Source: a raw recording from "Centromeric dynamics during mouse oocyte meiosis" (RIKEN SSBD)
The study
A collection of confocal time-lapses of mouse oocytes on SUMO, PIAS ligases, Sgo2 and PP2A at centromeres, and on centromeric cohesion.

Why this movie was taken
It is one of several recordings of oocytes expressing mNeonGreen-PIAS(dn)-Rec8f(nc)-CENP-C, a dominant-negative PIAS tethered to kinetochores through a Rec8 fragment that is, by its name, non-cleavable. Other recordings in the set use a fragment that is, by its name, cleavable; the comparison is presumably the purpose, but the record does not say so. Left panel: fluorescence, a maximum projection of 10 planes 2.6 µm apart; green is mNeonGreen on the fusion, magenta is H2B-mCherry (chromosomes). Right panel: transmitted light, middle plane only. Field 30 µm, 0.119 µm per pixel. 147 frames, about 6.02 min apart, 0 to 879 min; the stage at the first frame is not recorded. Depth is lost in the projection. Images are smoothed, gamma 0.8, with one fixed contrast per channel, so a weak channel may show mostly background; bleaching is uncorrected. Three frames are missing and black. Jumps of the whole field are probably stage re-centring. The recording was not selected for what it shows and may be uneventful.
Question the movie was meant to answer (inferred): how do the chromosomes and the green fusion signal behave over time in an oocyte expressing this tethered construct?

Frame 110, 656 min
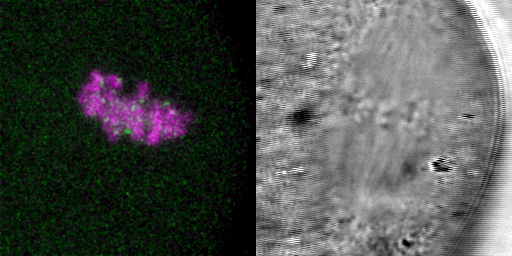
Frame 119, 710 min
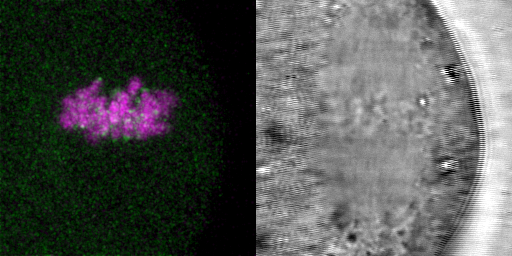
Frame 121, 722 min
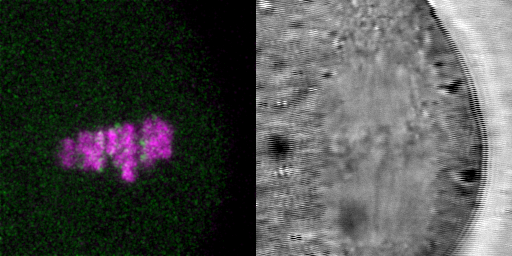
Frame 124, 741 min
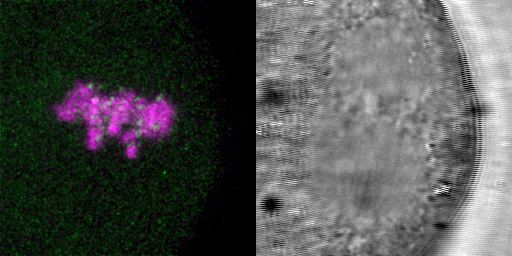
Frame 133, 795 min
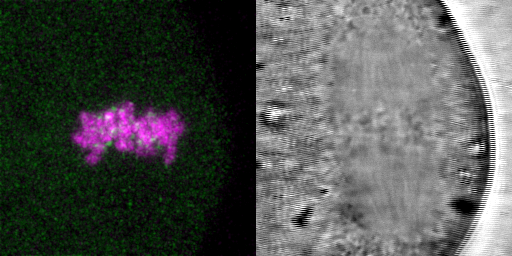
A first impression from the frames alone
Chromosomes or chromatids leave and rejoin the metaphase II plate for over four hours. Seen: free bodies or projections stand off the plate at 626, 650, 674, 741, 753, 849 and 867 min, on both faces, yet most chromosomes stay aligned and no anaphase II occurs. Known: cited work on normal mouse eggs keeps centromeres within about 2 µm of the equator with stable attachments (PMC6680117). Inference: lost centromeric cohesion in a few chromosomes, or persistently unstable attachment of paired sisters, could each do this. Bodies holding 3-4% of the set's H2B fall between a chromatid and a pair, so cohesion loss is not shown. The earlier summary reports similar bodies in two other non-cleavable recordings.

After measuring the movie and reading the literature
Small chromosome pieces repeatedly leave the egg's plate
In 2 of 2 testable mouse eggs carrying a lasting block of a SUMO enzyme at their centromeres, small chromosome bodies, probably single chromatids, repeatedly left the metaphase II plate and returned, whereas the one control egg seen clearly from the side showed none.

What could not be settled comes first. Nobody has counted sister centromeres in these bodies: the green signal is too weak, and my spot count failed on known dyads. The dataset has no PIAS-free tether, so the cause is untested.

The motion itself is real. In 13 of 45 usable frames from 101 to 147, this oocyte has a body fully detached from its metaphase II plate, 3.4-11.3 µm away. Bouts are separated by tight plates, and one body about 11 µm out is back six minutes later. Detached bodies lie on one face only; the other face shows only attached projections, which a control also shows. The count varies with threshold (8, 13 or 15 frames), but the bodies persist and lie in oocyte cytoplasm. The maximum projection hides depth and overlap, so it shortens distances and distorts sizes; it cannot create bodies several micrometres from a side-on plate.

It repeats in the only other testable non-cleavable oocyte, L13 (40 of 63 frames). L55, a cleavable oocyte seen side-on, has none in 50 frames, while a synthetic body was detected in 39 of 39. L44 also has none in 29, but only 11 are side-on. The contrast is therefore two oocytes against one clear control. The first bout here falls earlier after anaphase I than L55's side-on frames, so it may be late congression.

Size favours single chromatids. Free bodies hold 2.8% of H2B here and 2.3% in L13, against 4.7% for dyads in L36. But the smallest dyads, 2.7-3.7%, overlap this oocyte's values. In L13, both members of 5 of 8 simultaneous pairs are below the smallest dyads. Pairs lie on opposite sides in only 5 of 8 frames, so sisters at opposite poles are suggested, not shown. L13 also had a bivalent off the plate just before anaphase I, so its stray bodies may begin with a meiosis I error.

I conclude that single chromatids from lost centromeric cohesion are the best explanation, about 70%; unstable intact small dyads remain at about 20%. That lasting PIAS inhibition is the cause is inference.

Little is new. The source is very probably Ding et al. 2018, unopened, cited as showing that SUMO and PIAS maintain pericentromeric cohesin after anaphase I (PMC12436617). The nearest paper opened, PMC9858517, already shows chromatids leaving and rejoining the equator after partial Rec8 loss; normal eggs keep stable attachments (PMC6680117).

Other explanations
1) Intact small dyads with unstable attachment: about 20%. For: smallest ruler dyads 2.7-3.7% overlap L16's 2.8%; one body at a time in L16. Against: L13's pairs both at or below 2.3% in 5 of 8 frames.
2) Chromatids from an error in meiosis I rather than cohesion loss afterwards: about 10% as the whole cause, and plausible for L13 because of its off-plate bivalent at 54-56. Not tested for L16.
3) Late congression: could explain L16's first bout (105-114, roughly 145-200 min after anaphase I). L55's side-on frames begin only about 220 min after anaphase, so this bout has no matched control, and L44 shows a similar settling body. It does not explain 128-131 and 139-140, which follow tight plates and fall in the window L55 covers.
4) Tilt, projection or polar body: about 2%. Clear gaps of several µm from a side-on plate and cytoplasmic green round the bodies.
5) Overexpression or phototoxicity: not excluded; cleavable oocytes argue weakly against it.

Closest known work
PMC9858517 (opened at passages), nearest: metaphase II eggs with Rec8 partly degraded, H2B imaged every 5 min; single chromatids disperse and about 62% of misaligned ones return to the equator within 3 h. Same: leave-and-return motion. Differs: Rec8 Trim-Away in arrested eggs, not a PIAS block. Left as new: only that the motion is seen in two oocytes with this tether, with a size comparison; no new principle.
PMC12436617 (opened at passages): cites Ding 2018 for SUMO/PIAS; single chromatids when separase stays active.
PMC6680117 (opened at passages): normal eggs, stable attachments and stable distances until anaphase II.
PMC8629431 (opened at passages): single chromatids after cleavage of centromeric Rec8.
PMC3149067 (abstract only): chromatid scattering in extended mitotic metaphase.

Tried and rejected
Counting green spots per free body: known dyads mostly score one spot, so it cannot tell one sister from two. Maximum excursion as a score: 6 µm in en-face cleavable plates, so it does not separate constructs. L55 before frame 112: plate cut by the field edge; in 112-122 polar-body pieces were excluded by low local green (ratio 0.12-0.45). My first draft said L13's bodies were 'each too small for a dyad' and 'often opposite': checking gave 5 of 8 for each, so both were narrowed.

